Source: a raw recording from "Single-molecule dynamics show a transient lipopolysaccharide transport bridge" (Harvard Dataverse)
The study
The authors label one subunit at a time of the LPS transport machine (LptA, B, C, D or E), which carries LPS from the inner to the outer membrane, and record single molecules in bacteria, inferred to be live Escherichia coli.

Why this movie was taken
It is one of several recordings of labelled LptC, the subunit anchored in the inner membrane, in cells carrying arabinose-inducible extra wild-type LptC. This is an uninduced control, without arabinose, to compare with induced cells; there is no stimulus during the movie. Yellow to white: labelled LptC (tag and dye unknown), by TIRF, which lights only the cell side next to the coverslip. Blue: cell bodies from one inverted phase-contrast still taken about 23 s earlier and repeated in every frame, so it cannot show change and may be offset. Frames are 0.10 s apart, from 0 to 15.2 s of a 51 s recording; the crop is 30.7 µm wide, 0.080 µm per pixel. It is lightly smoothed with one static background subtracted; contrast is fixed and the brightest objects saturate. There is no bleach or drift correction. Spots can vanish by bleaching, blinking or leaving the lit zone; some may be dye stuck to the glass.

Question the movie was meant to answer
How do labelled LptC molecules behave, in position, movement and persistence, when extra LptC is not induced?

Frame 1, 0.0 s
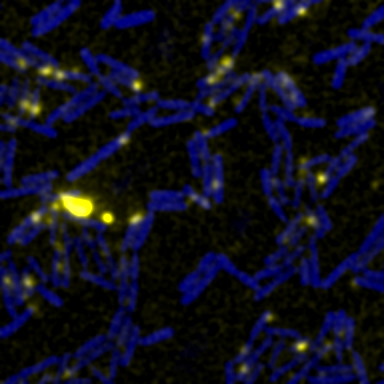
LptC is one link in a protein bridge that carries LPS to the cell surface. In other work, its single transmembrane helix associates with the inner-membrane transporter LptB2FG, while its periplasmic domain receives LPS extracted by LptB-driven ATP hydrolysis and passes it through LptA to LptD/E in the outer membrane. An LptC built into a complete bridge is tethered to both membranes and should barely move, because outer-membrane proteins are strongly confined. An unbridged LptC, alone or on the transporter, should wander in the inner membrane. Extra wild-type LptC could compete for transporter sites and free labelled copies; this uninduced control shows the balance without that deliberate excess, though leaky expression is possible.

At the start, labelled LptC appears as sparse, compact spots on a minority of the rod-shaped cells, some near poles or cell-cell contacts, while many cells show none. Compactness suggests molecules that moved little during the exposure, but one frame cannot establish bridging. Fainter haze along a few cells may be mobile or out-of-focus LptC, or autofluorescence. The saturated, cell-sized patch is far too bright for single molecules and is probably a dye-filled damaged cell or aggregate; the bright dot beside it is also suspect.

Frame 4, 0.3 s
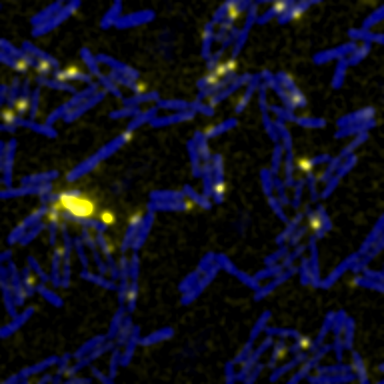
Labelled LptC already shows mixed behaviour. Several molecules hold position for all 0.3 s, including some in the row at the upper cell junction, as expected if they sit in bridges tethered to the outer membrane, though slow diffusion would look the same over so short a time. Others, such as the one at the tip of the long isolated cell, shift by a few tenths of a micrometre. Unshared directions and a still bright patch argue against stage drift; unbridged LptC wandering in the inner membrane is a plausible cause.

In two cells the diffuse or streaky signal gives way to a compact spot at another place in or beside the cell. This favours mobile LptC over the autofluorescence I allowed earlier, perhaps slowing, though one molecule vanishing as another appears is possible. In the right-hand cluster, one spot fades while a neighbour already faintly present brightens, so that is not a jump. Other losses could be bleaching, blinking or escape from the lit zone.

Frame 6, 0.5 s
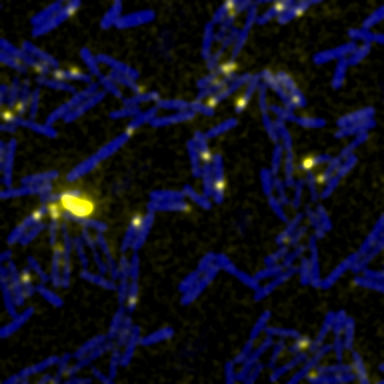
Labelled LptC keeps exchanging between a mobile and a localized look. In several cells, including the one near the base of the right-hand arch and the one just past the suspect bright dot, faint or streaky signal sharpens over two frames into a compact spot. Mobile LptC that is slowing, probably at a transporter or bridge, would do this; so would entry into the lit zone or a dye switching on partway through an exposure. Other molecules, such as those at the top edge and in the lower-right cells, barely move, which fits tethering but not uniquely.

Losses are just as quick, and at least one reverses. A molecule just below the right-hand cluster is nearly gone by 0.4 s, while the cluster molecule that had faded at 0.2 to 0.3 s is back within about 0.2 µm at 0.4 s, as a blinking dye on a nearly still LptC would be. Several in the upper-left row dim or shift. The row at the upper junction also loses part of its signal and rearranges, so I was too quick to call those molecules bridge-like.

The bright dot vanishes in one 0.1 s step, more like a single bright contaminant blinking off or detaching than a gradually bleaching aggregate.

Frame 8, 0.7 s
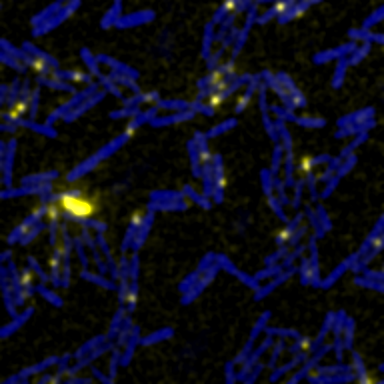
Labelled LptC does not stay in one motional state, so a short pause is weak evidence for a bridge. At the left edge, one of two neighbouring molecules holds still at 0.5 and 0.6 s, then appears about half a micrometre closer to the other at 0.7 s; a released or never-tethered LptC diffusing in the inner membrane would do this, though one dye going dark as another lights up is possible. The molecule at the tip of the long isolated cell, which shifted earlier, now stays put: it may have been captured, or be wandering slowly at the pole.

In the cells below the right-hand cluster, hazy signal sharpens over two frames into a spot, again suggesting slowing LptC. The two central molecules stay nearly in place but dim by 0.7 s, as does the saturated patch slightly, so weaker illumination or bleaching may contribute. Spots brightening elsewhere show this cannot explain everything.

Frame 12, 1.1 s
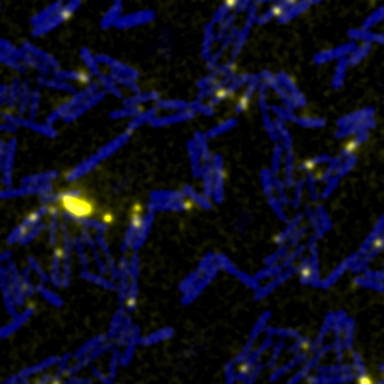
Labelled LptC separates more clearly here into a few lasting residents and many short visitors. The molecule in the cell at the right edge stays put through 1.1 s, and the one in the cell beneath the right-hand cluster sharpens and then holds. Both are reasonable bridge candidates, though 0.4 s cannot exclude slow inner-membrane diffusion.

Other molecules are brief: the left-edge pair disappears one after the other, and LptC in the short central cell is seen only at 0.9 and 1.0 s. Such stepwise losses suit single dyes bleaching or blinking as well as LptC resuming fast diffusion. In the cell below the centre, a second spot joins the first about a micrometre away, so it is not a jump; lying just beyond the cell outline, it may be stuck dye.

The molecule at the long cell's tip holds until 1.0 s, then dims. The bright dot beside the patch returns, making blinking likelier than the detachment I allowed earlier.

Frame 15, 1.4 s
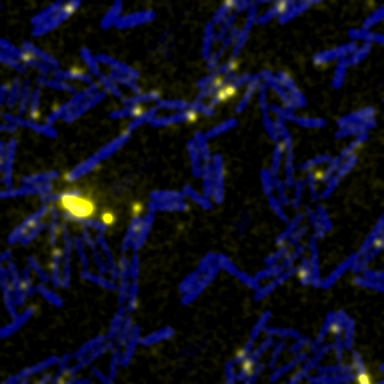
Labelled LptC shows slow motion inside a cell here, not just appearance and loss. In the rod at the upper-left edge, one molecule advances in small steps over four frames, about half a micrometre toward the pole. Fixed molecules elsewhere exclude drift, so this is probably inner-membrane diffusion, perhaps with the bulky transporter, and too mobile for a tethered bridge.

At the upper junction, localized signal gives way at 1.2 s to streaks in the neighbouring arch cells, then at least two compact spots sharpen side by side in the junction. LptC slowing there would fit, but crowding prevents linking the streaks to those spots. Just left of it, two more molecules emerge from faint signal.

The molecule at the right edge still holds, but the one beneath the right-hand cluster shifts about 0.3 µm, weakening its bridge candidacy. In the cell below centre, LptC dims while the spot beyond its outline stays fixed, supporting stuck dye.

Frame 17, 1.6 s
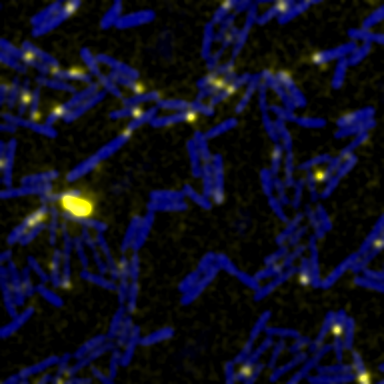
Labelled LptC in the cell beside the saturated patch is best explained by motion along the inner membrane: weak signal becomes two spots almost a micrometre apart at 1.5 s, then one streak between them at 1.6 s. Either one molecule swept along the cell during the exposure or two approached each other; neither looks tethered. The molecule beneath the right-hand cluster dims and re-sharpens about half a micrometre away, further weakening its bridge candidacy.

Residents contrast with these. LptC in the right-hand cluster, at the right edge and in the two chained cells left of the upper junction barely moves, as bridged molecules should. At that junction, however, one of the newly sharpened pair vanishes and the other dims in place, so confinement there was brief or the dye switched off.

In the long isolated cell, a molecule at the pole nearest the patch disappears while signal already present at the opposite pole, where the earlier resident sat, sharpens, so this was not a jump. The suspected stuck dye and bright dot fade without moving, consistent with bleaching or blinking.

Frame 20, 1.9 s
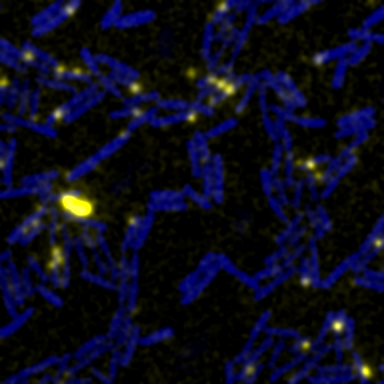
Labelled LptC shows reversible losses here, so a vanished spot need not mean a departed or bleached molecule. In the arch cell at lower right, one molecule dims at 1.8 s and brightens again in nearly the same place. Blinking, or brief motion within one exposure, would explain it. Faint signal also returns at the long cell's pole nearest the patch.

Beside the saturated patch, the streak resolves into separate spots at 1.7 s, favouring two molecules over the single sweep I allowed; both then fade. At the long cell's opposite pole, LptC edges about 0.4 µm along the cell, then partly back, as slow inner-membrane diffusion would look. A bright object at the lower-right corner shifts about half a micrometre.

The right-edge molecule still holds, remaining the best bridge candidate. The right-hand cluster's resident flickers while a second molecule sharpens about a micrometre away; both coexist, so this is not a jump. The residents left of the upper junction dim in place, showing how dye loss cuts short any binding time read from them.

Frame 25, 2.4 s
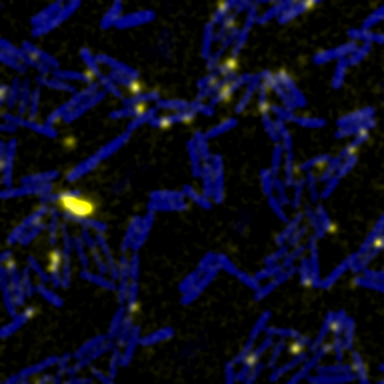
Labelled LptC can leave a localized state, not just enter one. In the lower-right group, one molecule holds still until 2.1 s, then slides about 0.8 µm over three frames, as expected if it leaves a temporary anchor and diffuses in the inner membrane. In the upper-left cells, another advances about 1 µm in small same-direction steps. Both are probably too mobile to be bridged to the outer membrane.

At the upper junction, three adjacent molecules hold until 2.2 s, then rearrange, while haze brightens in the arch beside them; crowding prevents linking the two. In the chained cells to the left, one dimmed resident returns about 0.3 µm away, supporting blinking or short-range motion over bleaching. Its neighbour stays visible as a second spot sharpens 1.7 µm away, so this is not a jump.

The right-edge molecule still holds. A new spot off the cells is probably stray dye, while the bright lower-right corner object is lost within two frames.

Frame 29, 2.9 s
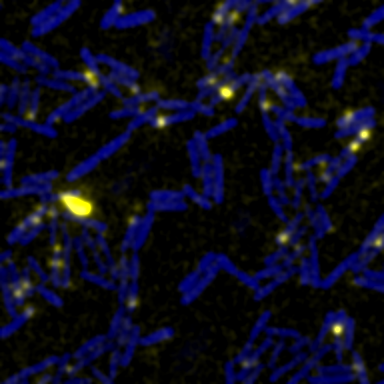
Labelled LptC at the upper junction passes from a blurred to a confined look: one elongated signal tightens by 2.7 s into a compact spot that holds and brightens to 2.9 s. LptC settling onto a transporter or bridge would do this, but its unusual brightness also allows two overlapping dyes. The neighbour above it dims nearly in place, so the two did not merge.

In the right-hand cluster, two molecules about a micrometre apart brighten and then stay almost still, making them additional bridge candidates. The right-edge molecule has now lasted about two seconds, though dimmer.

Among the chained cells, one resident holds throughout and another until 2.8 s, before almost disappearing in one frame; a lower-right molecule likewise vanishes after 2.7 s without visible travel. Both losses suit bleaching or blinking as well as release. The off-cell spot also stays fixed, then vanishes, supporting stuck dye.

Upper-left LptC instead stretches into a short streak at 2.9 s, either resumed diffusion or a second molecule alongside.

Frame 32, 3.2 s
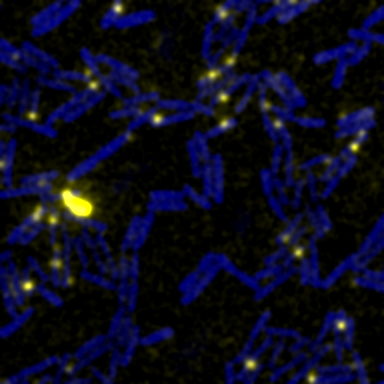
Labelled LptC in the upper-left cells now answers the question left at 2.9 s: the streak separates into two spots about a micrometre apart that coexist through 3.2 s, so it was two molecules rather than one resuming diffusion.

At the upper junction, the very bright spot stretches, re-tightens and ends much dimmer. This favours two overlapping dyes, one since lost or moved off, and weakens my reading of one molecule settling. Beside it, haze becomes a two-lobed signal at 3.1 s, then one compact spot. In the short cell just below, faint signal at 3.1 s sharpens at 3.2 s; here and in the lower-right group, slowing LptC is plausible, as is entry into the lit zone.

The right-edge molecule fades at 3.0 s and is gone by 3.1 s. Bleaching or release would look alike, so its stay is only a lower limit on binding if it bleached. The chained-cell resident wobbles by about 0.3 µm, looser than a rigid bridge would suggest, while one right-hand-cluster resident holds and its partner dims.

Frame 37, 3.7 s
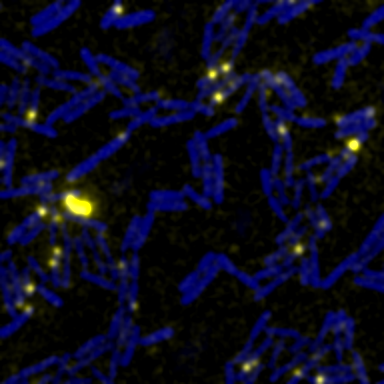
Labelled LptC in the right-hand cluster shows mobile and confined molecules meeting. The resident stays put while its neighbour brightens, closes from about 1 µm to 0.7 µm by 3.5 s, then gives way to one unusually bright spot at the resident's position through 3.7 s. Summed brightness fits two overlapping dyes, but not necessarily a shared machine: optical resolution is far coarser than a transporter, and the molecules may lie in adjoining cells.

At the upper junction, one molecule shifts about half a micrometre, then holds from 3.5 s; another stretches at 3.4 s and then tightens. Both are plausibly slowing LptC. In the short cell below, however, the spot fades by 3.3 s and is gone at 3.4 s, so my slowing reading there lacks support.

The chained-cell resident slides about 0.5 µm along its cell while dimming, then disappears, further against a rigid bridge. In the cells below the right-hand cluster, one molecule stays nearly still throughout. An off-cell spot appears, stays fixed and vanishes, again probably stuck dye.

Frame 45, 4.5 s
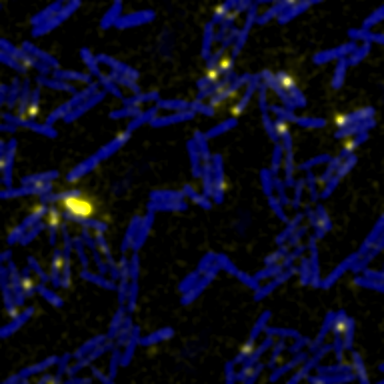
Labelled LptC at the right-hand cluster separates again: the unusually bright spot stretches into two lobes at 4.0 and 4.1 s, rounds up, stretches along another axis at 4.3 and 4.4 s, then becomes one dimmer spot by 4.5 s. This supports two overlapping dyes moving relative to each other rather than a stable shared machine; one has since bleached, blinked or moved away. At 4.5 s a faint, still signal over 2 µm away, at the end of the neighbouring cell pair, brightens sharply; it is a separate site.

In two arches, at upper right and lower right, haze tightens into a compact spot by 4.1 s that brightens and persists to 4.5 s. The upper-right one creeps about half a micrometre as it sharpens, then nearly stops. Mobile LptC being captured by a transporter or bridge would look like this, although entry into the lit zone remains possible.

The left molecule at the upper junction and one below the upper-right arch stay put throughout, remaining bridge candidates. The junction's lower molecule vanishes at 4.3 s, while another spot lies over a micrometre away, so it did not jump. In the chained cells, signal returns at 4.0 s within 0.2 µm of where LptC was lost, suggesting blinking or a second visitor. The still molecule below the right-hand cluster dims and is gone by 4.0 s.

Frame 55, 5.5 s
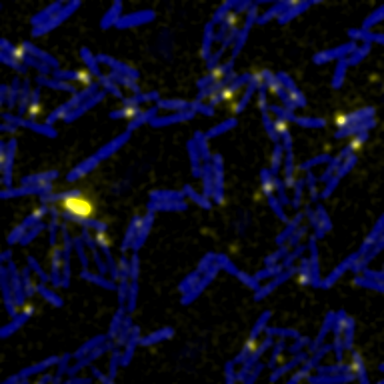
Labelled LptC at several sites goes dim and then recovers in place, so an interrupted signal need not mean an interrupted stay. The molecule below the upper-right arch nearly blurs out at 5.0 s, then sharpens at the same spot, and the lower-right arch spot likewise returns. Neighbours brighten meanwhile, which argues against a lamp dip. A blinking dye on an anchored LptC fits best, though a second molecule visiting the same site is possible.

The right-hand cluster holds two sites over 2 µm apart that behave differently. At the end of its upper cell pair, the spot that flared at 4.5 s falls back near its earlier dim level by 4.7 s, then flares again at 5.5 s without moving; two levels at one place suit a second dye joining a steady one, at least as well as one blinking dye. At the older site, signal dims at 4.6 to 4.7 s, returns bright by 4.9 s, then shifts about 0.4 µm at 5.3 s, too loose for a rigid bridge.

The upper-right arch molecule is gone by 4.7 s, so the capture I inferred there was brief or ended by dye loss. In a cell further down, LptC shifts about half a micrometre, is lost at 5.0 s, and signal reappears about 1 µm back along the cell, as a mobile molecule might.

The upper junction's left molecule still holds, though dimmer, while three others among the upper-left cells sharpen by 5.2 s and largely stay put.

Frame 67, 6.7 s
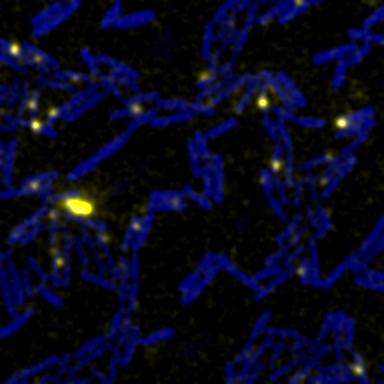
Labelled LptC keeps turning over at most sites while one stays occupied, the contrast expected if a few molecules are anchored and others exchange or lose their dye. In the right-hand cluster, the upper site dims slightly around 5.8 and 6.3 s but regains full brightness within about 0.2 µm, strengthening its bridge candidacy; lying at the cells' edge, it could still be stuck dye. The cluster's older site splits into two spots at 5.7 s and is empty by 5.9 s.

The long-held molecule below the upper-right arch is lost by 5.9 s. Faint signal about 3 µm further down was already present at 5.6 s, before that loss, so it is a different molecule. It brightens by 6.2 to 6.3 s and creeps only about 0.4 µm, as slowing LptC would. A third molecule below it moves up about 1 µm before vanishing, too mobile for a tethered bridge.

The upper junction's bright pair fades by 5.9 s, ending its left member's candidacy or its dye. Another molecule appears within the arch at 6.5 s and holds. An off-cell spot flares without moving, then vanishes, again like stuck dye.

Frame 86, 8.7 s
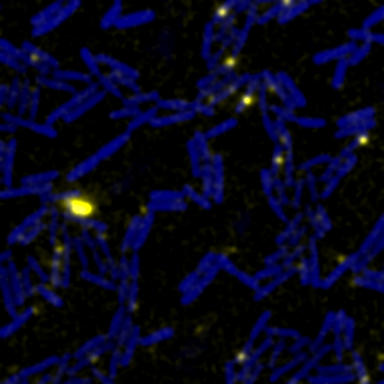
Labelled LptC turns over at nearly every site here, including the best bridge candidate: the right-hand cluster's upper resident is still bright at 7.0 s and gone by 7.3 s, after creeping about 0.3 µm, which suits neither stuck dye nor a rigid tether. The spot present in the cluster at 8.7 s lies about 2 µm away and appears only at 8.4 s, so it is probably another molecule. Bleaching or release could each have ended the long stay.

Other molecules look slowed rather than rigidly fixed. In the topmost cells, LptC shifts about 0.8 µm within one frame at 7.4 s, then holds, though a second dye lighting up there would look the same; one in the cell beside the lower-right arch flickers while creeping about 0.6 µm after 7.7 s. In the long isolated cell, LptC near the patch-side pole creeps about half a micrometre poleward over one second before vanishing. The arch molecule seen since 6.5 s dims in place by 8.1 s.

In the arch's short central leg, streaked signal resolves into two spots at 8.4 s, then one compact spot: mobile LptC pausing is plausible, but the gaps prevent secure linking. A spot beside the lower-right cells disappears and returns in place, suggesting blinking stuck dye.

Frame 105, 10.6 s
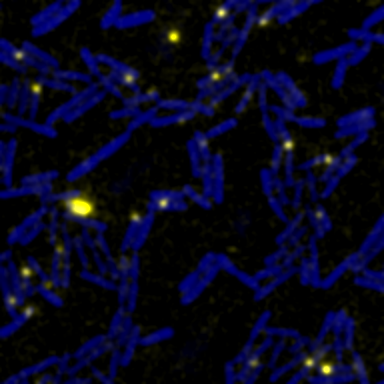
Labelled LptC passes from mobile to held in the cell branching right of the arch: haze along the cell at 9.0 s tightens by 9.3 s into a spot near one end, which brightens and stays within about 0.3 µm until it dims at 10.6 s. Capture by a transporter or bridge is plausible, although a fainter second spot at 9.3 s shows that the haze may have come from more than one molecule.

The right-hand cluster's newer molecule holds through 10.0 s and is gone by 10.3 s, and one in the lower-right group holds from 9.6 s; both are bridge candidates. So is one among the cells below the patch, which keeps its place throughout. An off-cell spot is equally still from 9.3 s while brightening, so immobility alone cannot exclude stuck dye.

LptC at the arch apex drifts about 0.7 µm by 9.2 s, then gives way to haze by 9.6 s, consistent with release or with diffusion that was merely slow. The short central leg empties, then regains a spot about half a micrometre away: a returning molecule or a newcomer.

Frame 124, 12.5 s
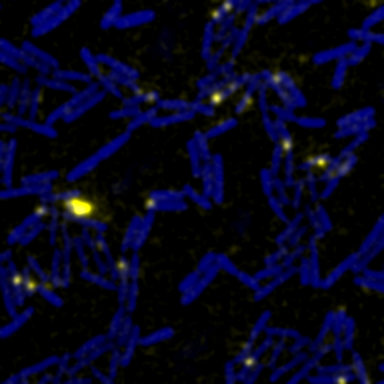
Labelled LptC shows tethered-looking and mobile behaviour side by side here. In the chain of cells below the centre, one molecule sharpens by 10.9 s and keeps its place to 12.5 s while its brightness rises and falls, a good bridge candidate. Another, partway down the arch's right limb, disappears at 11.6 s but returns within about 0.3 µm by 11.9 s, more like a blinking dye on anchored LptC than release.

In the cell branching right of the arch, the molecule that dimmed at 10.6 s recovers, so that was not the end of its stay. It later creeps about half a micrometre, loosening the capture reading, while a second spot coexists over 1 µm away.

LptC in the short central leg sharpens from haze, climbs roughly a micrometre by 11.9 s, edges back and dims: probably slow inner-membrane diffusion. Near the arch apex, haze tightens by 11.9 s but dims by 12.5 s, so any capture was brief or dye loss hid it.

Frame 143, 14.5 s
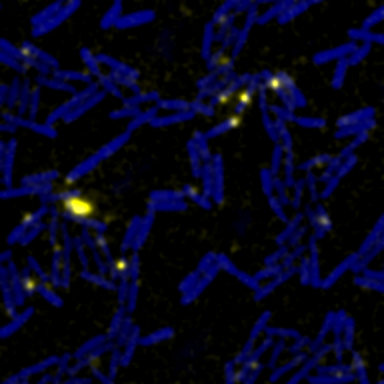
Labelled LptC in the chain of cells below the centre gives the longest bridge-like stay now in view. The molecule there since 10.9 s is lost at 13.9 s, returns in place by 14.1 s, dips once more at 14.3 s and is bright at 14.5 s. Its position scatters by only about 0.02 µm, so blinking dye on anchored LptC fits well, though a stuck dye would be as still and a second visitor could mimic the return. Just above it, another molecule creeps about 1.3 µm from 12.9 to 13.8 s with small reversals, as inner-membrane diffusion would look and too mobile for a tether to the outer membrane. It then lingers within about 0.3 µm until 14.3 s before vanishing: slowed, perhaps captured.

Left of the upper junction, one LptC holds its place until 14.2 s and is gone at 14.5 s, by release or dye loss. At the junction, the bright molecule stays nearly put until 13.8 s, dims, and a spot then sits roughly 0.7 µm away, plausibly the same molecule freed and slowed again. In the short central leg, compact LptC gives way to faint streaks, then re-sharpens within about 0.6 µm, suggesting repeated pausing.

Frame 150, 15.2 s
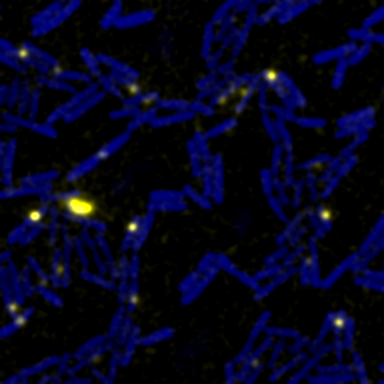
Labelled LptC at its longest-held site, in the chain below the centre, stays put but dims from 14.9 s and disappears at 15.2 s. Its stay of roughly four seconds, with interruptions, suits a bridge, but it vanished before and returned, so this could be release, bleaching or another blink. Just above it, signal returns at 14.6 s near where the creeping molecule was lost and then holds within about 0.1 µm to 15.2 s: probably that molecule, now confined, or a newcomer.

Elsewhere LptC appears to pass from mobile to held: haze in the cells below the right-hand cluster and at the lower-right arch tightens to spots that persist through 15.2 s. Other bright spots creep 0.5 to 0.7 µm, including those at the arch apex and beside the saturated patch, so brightness does not mark a tether. At the upper junction, a streak at 15.0 s becomes compact for one frame and then dims, at most a fleeting pause.

The labelled pool has thinned since the start: bright spots per frame have fallen by over a third and haze over the cells by about half, as bleaching would do. Without induced LptC, the molecules followed so far include long-held, slow and briefly seen ones; dye loss prevents reading their proportions as bridge occupancy.

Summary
LptC links the inner-membrane LPS transporter LptB2FG to the periplasmic bridge of LptA, which reaches LptD/E in the outer membrane. In other work, an inner-membrane protein coupled to outer-membrane proteins takes on their restricted mobility [PMC5852019], so bridged LptC should stay nearly still while unbridged LptC wanders.

Labelled LptC behaved in both ways throughout. One molecule at the right edge held from 0.7 to 3.0 s, one at the upper junction from 3.2 to about 5.7 s, and one in the chain below centre from 10.9 to 15.1 s with brief gaps. The right-hand cluster had separate sites over 2 µm apart: one occupied from 2.4 to 5.8 s by dyes that met, split and shifted, and one from 3.3 to 7.1 s that changed brightness and finally crept. Others moved: one slid 0.8 µm by 2.4 s, and another crept about 1.3 µm from 12.9 s before lingering. Haze often tightened into spots (4.1, 9.3 s), plausibly LptC slowing at a transporter or bridge. Most stays were brief. Bright spots per frame fell by over a third and cell haze by about half, consistent with bleaching, while the typical step of the remaining spots hardly changed.

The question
Partly answered. Without induction, labelled LptC is a mixture: some molecules hold position for two to four seconds, some creep (1.4, 2.4 and 13 s), and many appear for only a few frames. Several seem to switch between mobile and held states. The stillest (right edge, upper junction, chain below centre) scattered by only 0.02 to 0.04 µm, whereas the right-hand-cluster sites scattered by 0.1 to 0.3 µm, too loose for the simplest rigid bridge. Persistence is not settled: signals returned in place at 5.2, 11.9 and 14.1 s, so blinking may split stays and bleaching shorten them. Off-cell dye was just as still (9.3 to 10.9 s), so stillness alone does not prove a bridge; nor does loose confinement, since even inner-membrane TonB stays within about 0.27 µm in other work [PMC5147803]. The movie cannot give a bridged fraction. By one simple count, spots belonging to stays of a second or more made up 19 to 35% in three uninduced recordings and 16 to 26% in three induced ones; these overlap, so no effect of extra LptC is shown without proper tracking.

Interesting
LptC often moved at an intermediate rate. Displacements of 0.5 µm in about 0.4 s, 0.8 µm in 0.3 s or 1.3 µm in 0.9 s imply very roughly 0.2 to 0.6 µm²/s if diffusion is free, and might represent LptC on an unbridged transporter. Confidence is low; these are hand-picked tracks. Comparing diffusion with labelled LptF or LptG, and with LptC mutants unable to bind them, would test this.

LptC reappeared at similar places long after earlier signal was lost, as at the lower-right arch (on and off from 1.4 to 5.4 s, then again at 15.0 s) and in the cell below centre (0.0, 6.7 and 15.2 s). These may be preferred bridge sites, or simply where membrane best meets the lit zone. Confidence is low. Two-colour imaging with LptD and a uniform membrane dye would separate these.

Some cells, such as the bent group at lower centre, show LptC only for a frame or two (8.4 and 10.0 s), while others light repeatedly; this group makes up about 3% of the cell area but gave about 0.1% of the bright spots. Expression, labelling or contact with the glass may differ. I am fairly sure of the pattern, not the cause; bulk labelling with a membrane counterstain would help.

